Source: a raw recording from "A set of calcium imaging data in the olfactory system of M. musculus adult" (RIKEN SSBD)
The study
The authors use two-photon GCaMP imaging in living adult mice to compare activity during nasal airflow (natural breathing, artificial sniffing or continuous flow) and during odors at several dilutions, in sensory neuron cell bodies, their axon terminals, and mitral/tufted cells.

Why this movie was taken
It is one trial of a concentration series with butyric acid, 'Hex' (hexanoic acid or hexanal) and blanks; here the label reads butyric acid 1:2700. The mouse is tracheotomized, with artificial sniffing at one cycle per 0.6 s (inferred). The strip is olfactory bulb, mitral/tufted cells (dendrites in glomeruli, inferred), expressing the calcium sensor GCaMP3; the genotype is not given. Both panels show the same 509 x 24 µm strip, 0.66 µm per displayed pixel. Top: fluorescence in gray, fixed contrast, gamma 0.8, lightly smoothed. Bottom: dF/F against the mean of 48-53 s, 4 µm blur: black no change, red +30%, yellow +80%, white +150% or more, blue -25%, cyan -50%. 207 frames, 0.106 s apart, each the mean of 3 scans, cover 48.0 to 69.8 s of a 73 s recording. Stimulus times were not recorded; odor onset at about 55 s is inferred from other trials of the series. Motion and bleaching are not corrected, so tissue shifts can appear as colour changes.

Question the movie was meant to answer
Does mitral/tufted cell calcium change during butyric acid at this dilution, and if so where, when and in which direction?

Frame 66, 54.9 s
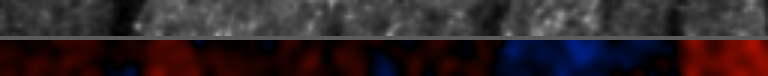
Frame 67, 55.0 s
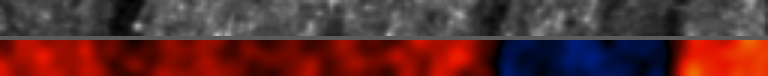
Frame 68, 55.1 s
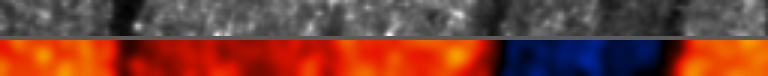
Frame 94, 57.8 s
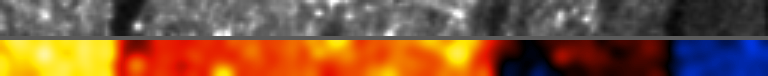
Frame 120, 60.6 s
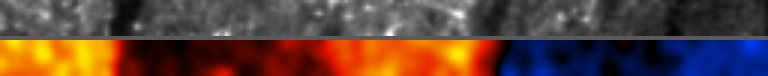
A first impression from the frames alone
The first glomerulus to be excited is the one that flips to suppression and loses its sniff rhythm. Seen: far-end cells rise first (54.9 s), peak near 63% at 55.5 s, cross baseline by about 56.5 s, then lie flat at about 15% below it without a sniff ripple until about 62.5 s. Neighbouring territories keep cycling. Inference: earliest onset suggests the most sensitive receptor input. Losing the airflow ripple as well suggests the input itself is switched off rather than inhibition being added to a working input. Besides receptor adaptation and presynaptic inhibition, the notes did not consider depolarization block of strongly driven sensory neurons. That would silence odor and airflow drive together and would last longer at higher dose, as the notes report for the 1:900 and 1:100 trials. A GCaMP signal near its floor could also hide a small ripple.

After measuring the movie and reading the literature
First-excited glomerulus goes silent, losing its sniff rhythm
In one mouse, in all three butyric acid trials opened, the smell-relay unit that responded earliest was active for about a second and then went quiet and stopped following the sniff rhythm, perhaps because its sensory neurons in the nose were overdriven, as a 2024 paper argued for other odors.

This is one territory in one mouse, with one trial per dose, and nothing here records the sensory input. The cause is inferred.

Mitral/tufted cells in resting glomeruli follow each artificial sniff. When butyric acid 1:2700 arrives, the far-end territory (F) rises first, by less than a frame at threshold. It peaks at +134%, is below baseline about 1.5 s after onset, then lies flat at -31%. Its sniff ripple falls from 11.1% to 0.6%, the noise limit, while 5 of 5 other territories keep theirs. A tenth of the normal ripple would have been detected. Clipping, black offset, repeated frames and a shifted sniff frequency do not explain it. Averaging three scans affects all territories alike. Shift is at most a pixel.

The flip and ripple loss occur in 3 of 3 butyric acid trials, 0 of 1 blank and 0 of 1 'Hex'. In tiles of F the ripple falls below a quarter in 23 of 24, against 0 of 16 in the two controls. Recovery begins at 62.6 s at 1:2700, is a trace at 1:900 and absent at 1:100, but the excerpt ends at 69.8 s and the strongest dose apparently came first. In the one trial with recovery, F returns sniff by sniff and overshoots to +109%. This rebound, outside the reader's window, suggests a sensitive input returning to its working range as odor fades.

The reader's depolarization block is already in print as a mechanism. PMC11633753, the nearest paper opened, reports the most sensitive glomerulus turning transient, falling below baseline and rebounding late, in sensory terminals as well, with GABA-B and D2 blocked, and models it as spike block in the nose. I put this at about 60% here.

Several measurements go against it or blur it. F's peak does not shrink at strong dose and F does not lag, unlike in that paper. At 1:100 A and C also lose ripple late without falling below baseline. Under Hex, D/E lose three quarters of their ripple by suppression alone. B's peak falls as dose rises, 130, 74, 15%, which could be inhibition. Against neighbour-driven inhibition, at 1:100 A and C are nearly back to baseline while F stays silent, but unseen glomeruli could contribute. Adaptation without block cannot be separated from dendritic calcium, and a small spike ripple may hide near the sensor's floor.

What is left as new is a third odor and the loss and enlarged return of the airflow rhythm, which I did not find in the parts of that paper read. It follows naturally from the published model. The source paper was not found. The decisive test is terminal calcium or glutamate in F over weaker dilutions in random order, with receptor-neuron spikes.

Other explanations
1. Transduction adaptation without spike block, about 18%. For: brief response, late ripple loss in A and C at 1:100. Against: it need not drop activity below baseline, although a shared transduction pathway could silence airflow too. Not separable here. 

2. Lateral or presynaptic inhibition, about 14%. For: in Hex, D/E are suppressed and lose about three quarters of their ripple with no excitation; B's peak falls with stronger butyric acid, 130, 74, 15%, as growing inhibition would give (B being blocked too is the alternative). Against: at 1:100 A and C are back at +8 and 0% while F is at -30%, though unseen glomeruli could inhibit; Hex excites A, B and C without silencing F; GABA-B block spared adaptation in PMC11633753 and suppression in PMC8578712, which spares postsynaptic inhibition as a rival. 

3. Intrinsic mitral/tufted mechanisms, about 5%. Against: calcium is low; 7 s of strong Hex activity gives no silence. 

4. Motion, focus, bleaching or display, under 3%. 

Separate caveat, about 35%: the calcium sensor's nonlinearity near its floor hides a small residual ripple in spikes or glutamate. Display clipping is excluded.

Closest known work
Nearest: PMC11633753 (opened; Sci Adv 2024). Same: urethane-anesthetized mice; most sensitive 'primary' glomerulus turns transient at strong dose, falls below baseline, rebounds with a strength-dependent delay; seen in mitral/tufted dendrites and sensory terminals; adaptation survives GABA-B/D2 block; model gives depolarization block ending spontaneous firing. Different: ethyl tiglate and hexyl acetate, GCaMP6f, smaller peak and later activation at strong dose. Left as new: loss and enlarged return of the airflow rhythm, not mentioned in the passages read or found by keyword; figures not seen. 

PMC7198493 (opened in part). Receptor neurons silenced by depolarization, also during airflow. Different: drastic airflow silencing is in OMP-knockout neurons; no glomerular imaging. 

PMC11908152 (opened in part; preprint). Sensitive mitral/tufted glomeruli non-monotonic with dose. Different: explained by inhibition, described as not rapid adaptation. 

PMC8578712 (opened in part). Mitral/tufted suppression persists under GABA-B block; the passages read show no flip from excitation. 

Lecoq et al. 2009: seen only in a reference list, not read.

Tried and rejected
Rejected: clipping at the display floor, unknown black offset, repeated frames, ripple shifted to another frequency; whole-field motion, saturation; blank as cause; sustained activity as sufficient cause (Hex); inhibition tied to A and C activity in the late phase of 1:100. 

Averaging and excerpting: each frame is a mean of 3 scans, giving 5-6 frames per 0.6 s sniff; this would attenuate all territories alike and leaves the ripple intact in the others and in F before odor. The excerpt ends at 69.8 of 73 s, so recovery at 1:900 and 1:100 is cut off. The single plane cannot exclude local focus change. 

Weak or against: onset lead below or about one frame; F not first in Hex; fixed-frequency phase in late windows uninformative; blank dips slightly in D/E (-7%) and B (-5%) in the odor window, so small changes there need not be odor; F's pre-odor brightness falls across trials by file order, 56, 50, 42, 38, 40.

Not run because no data: weaker dose, repeats, blank after odor, axon imaging, drugs.

